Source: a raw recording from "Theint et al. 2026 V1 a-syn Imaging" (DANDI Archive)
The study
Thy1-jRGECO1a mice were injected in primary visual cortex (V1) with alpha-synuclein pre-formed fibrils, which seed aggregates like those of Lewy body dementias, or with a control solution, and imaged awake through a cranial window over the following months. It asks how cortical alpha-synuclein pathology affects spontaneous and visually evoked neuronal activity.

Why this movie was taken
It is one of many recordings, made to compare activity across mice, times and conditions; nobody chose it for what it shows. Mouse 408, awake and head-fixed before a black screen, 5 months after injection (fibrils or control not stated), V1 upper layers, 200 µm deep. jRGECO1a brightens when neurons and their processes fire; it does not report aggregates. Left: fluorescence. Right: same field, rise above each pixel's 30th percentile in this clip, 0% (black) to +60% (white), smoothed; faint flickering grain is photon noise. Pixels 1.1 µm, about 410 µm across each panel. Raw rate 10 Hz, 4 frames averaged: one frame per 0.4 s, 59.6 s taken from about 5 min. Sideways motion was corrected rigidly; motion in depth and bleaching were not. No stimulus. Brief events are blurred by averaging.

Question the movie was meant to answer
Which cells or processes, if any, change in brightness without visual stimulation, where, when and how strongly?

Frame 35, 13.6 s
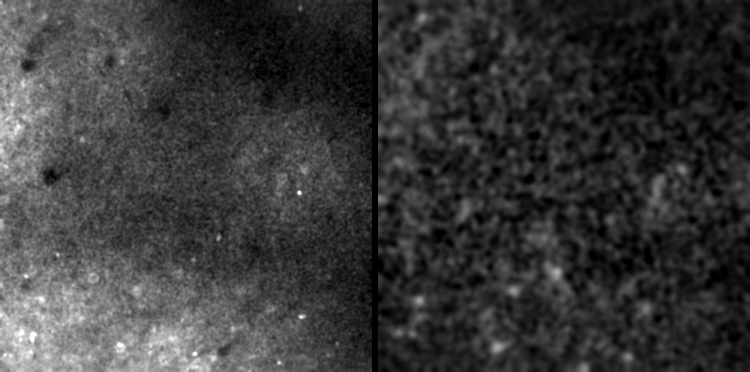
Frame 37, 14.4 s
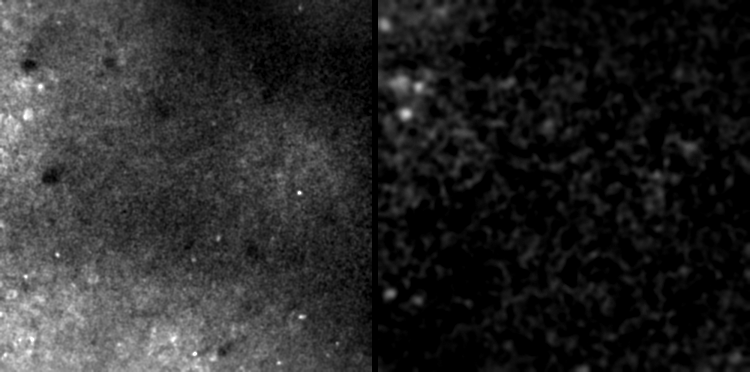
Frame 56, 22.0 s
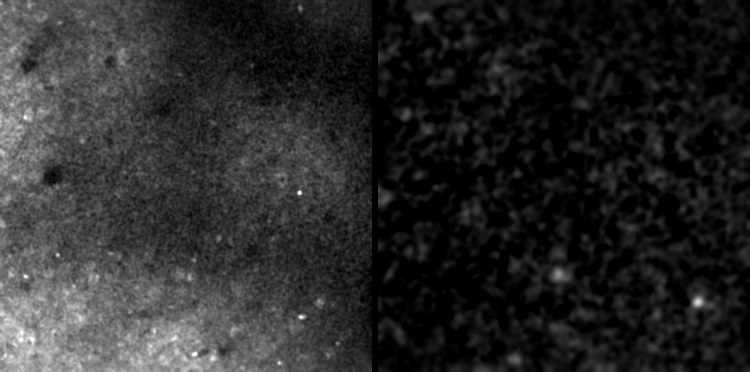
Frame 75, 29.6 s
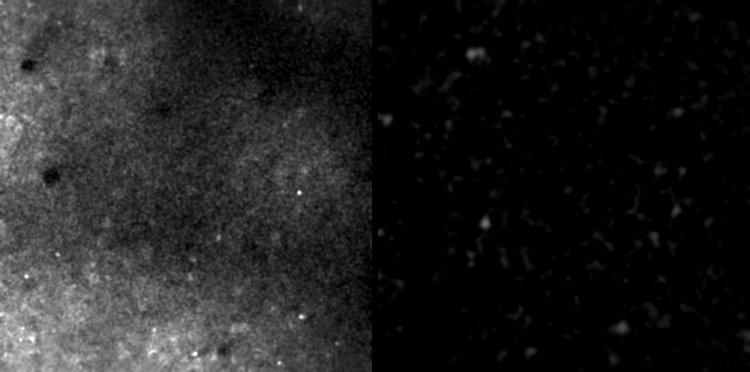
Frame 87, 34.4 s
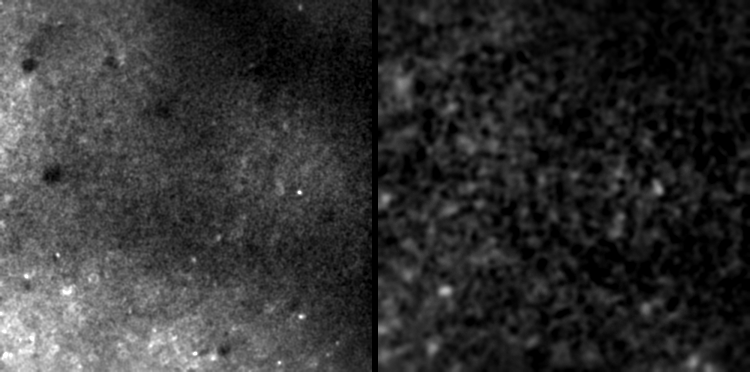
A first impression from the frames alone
The most repeatedly active source drops out when the network becomes most active. Seen: this source stands out at one fixed place in many sampled frames up to 47.6 s (8.4, 15.2 weakly, 20.4, 23.6, 25.2 weakly, 28.8, 30.4, 42.0, 42.4, 44.0, 47.6 s). Several of these are quiet moments, and the notes count about 13 episodes. In the sampled frames from 49.2 to 58.8 s, when shared neuropil rises are strongest and many other somata join, it does not stand out. A faint spot returns at its place at 59.6 s, in near silence. Its relation to shared activity is mixed, because it also fired during the 18.0 and 24.8 s rises. Inference: the cell or process may be suppressed in the late state, or driven by input that weakens when shared drive grows. The summary reports its repetition but not this dropout. The sample is small, and neuropil could hide weak events.

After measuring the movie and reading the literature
A busy neuron quiets when its surroundings brighten
In one minute of visual cortex activity, the most often active cell went quiet for about eight seconds while the surrounding tissue was brightest, and 13 of its 15 bursts began just after dim moments, but this was one cell in one short clip and may be an ordinary cell that does not follow the crowd.

First, what is missing. Running, pupil and the other four minutes at 10 Hz were not available, so no state or cause can be assigned. A general rule was tested and failed: dropouts in the brightest ten seconds are no commoner than shifts predict in any of five movies.

What is seen concerns one source. It is the most repetitive of 120, with 15 episodes above 30%. Its shape, an eccentric spot with a faint arc, suggests a small or partly out-of-plane neuron; that is inference.

The reported dropout is real but overstated. From 49.2 to 56.4 s the source stays at or below 20%, and 49.2-58.8 s is its quietest ten seconds. Yet it fires at 56.8 and 57.6-58.4 s, up to 34%, during a shared rise. It is above 30% in none of 13 shared peaks, but exceeds 30% within 1.2 s after 4 of them. The nearly silent first 8 s is also bright, while another pause falls in a dim period.

The cell did not leave view: its resting brightness, nearby static puncta and lateral position hold, and the unsubtracted trace shows the same pause.

Beyond the dropout, 13 of 15 onsets follow a frame in the dimmest third (0 of 140 shifts). The source's correlation with global brightness 0.4 s earlier is -0.35, matched by no other of 27 sources here and none of 141 in four other movies. It holds before the late window (-0.39) and in both halves. Against it: simultaneous correlation is near zero; the smoothed correlation vanishes over 8-48.8 s, where two other sources match the lag value; removing a 3.6-s running mean leaves only -0.12; and the mean of other compact sources shows little relation. The lag was found, not predicted.

Processing could contribute. Averaging four frames blurs onsets, so lags below 0.4 s are unresolved. The 60-s excerpt holds one strong bright epoch and may exaggerate its match to one pause. A single optical plane leaves axial motion: structure falls as brightness rises (r = -0.73), though the lag effect is -0.28 without it. The 30th-percentile baseline cannot by itself create the silence, because the resting brightness is unchanged.

The likeliest reading is one neuron inversely coupled to diffuse activity. About 10% of excitatory V1 cells decrease with running in darkness (PMC5030095), and coupling varies widely (PMC13171287). Little is left as new. Chance is a serious rival for the dropout itself. Injection group and source paper were unavailable, so no link to alpha-synuclein is drawn.

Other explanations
1. Chance alignment of a bursty cell's pause with the bright epoch (about 33%). For: comparable pauses at bright and dim times; counts of low sources in the brightest 10 s are 3/27, 4/65, 2/37, 1/19 and 0/20 against 1.26, 3.03, 1.73, 0.89 and 0.93 expected, none above the 95th percentile of shifts; source and lag chosen after looking. Against: 13 of 15 onsets after dim frames; 0 of 134 shifts familywise. This rival explains the dropout better than it explains the lag effect.
2. Axial motion or out-of-focus brightness (about 14%). For: field structure falls as brightness rises (r = -0.73), and the source follows structure by 0.4-0.8 s (r = 0.21, 0.26). Against: static puncta and resting brightness hold; zero-lag r with structure 0.06; lag r still -0.28 after regressing structure out.
3. Neuropil masking or over-subtraction (about 3%). The raw trace shows the same pause and a weaker lag effect.
4. Alpha-synuclein acting on this cell: untestable; group and aggregates unknown.

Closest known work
Nearest, opened: PMC5030095 (Pakan 2016). Mouse V1 two-photon; in darkness 28% of excitatory neurons respond to locomotion and about 10% decrease with it; 11% of SST cells decrease. Same: a minority suppressed in an active state without visual input, awake upper-layer V1. Differs: running measured, many cells, GCaMP6f. Left as new: only one example with a 0.4-0.8 s lag to diffuse brightness, state unmeasured.
PMC13171287 (passages opened): population coupling, soloists and choristers, macaque V1/V4, spontaneous activity included. Same: coupling varies across cells. Differs: spikes, monkeys.
PMC8853659 (opening only): diverse arousal influences on cortical populations.
PMC8643497 (opening only): cortical dysfunction after alpha-synuclein seeding.

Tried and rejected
Saturation, lateral drift, dimming of static puncta and neuropil subtraction were tested and do not explain the silence. Axial movement, tested through structure correlation, could explain part of the lag effect. Matching the cell into the 4-month movie failed because fields only half overlap. A population excess of dropouts was sought in five movies and not found. The lag effect was sought in 141 sources of four other movies and not found. A crash in a check was fixed and rerun in a check. My first draft gave the relation to other compact sources as -0.05 and -0.03 at zero-to-short lags; those values belong to longer lags. Correct values in a check are +0.14 at zero lag, +0.06 at 0.4 s and -0.09 at 0.8 s, which leaves the conclusion of little relation unchanged.

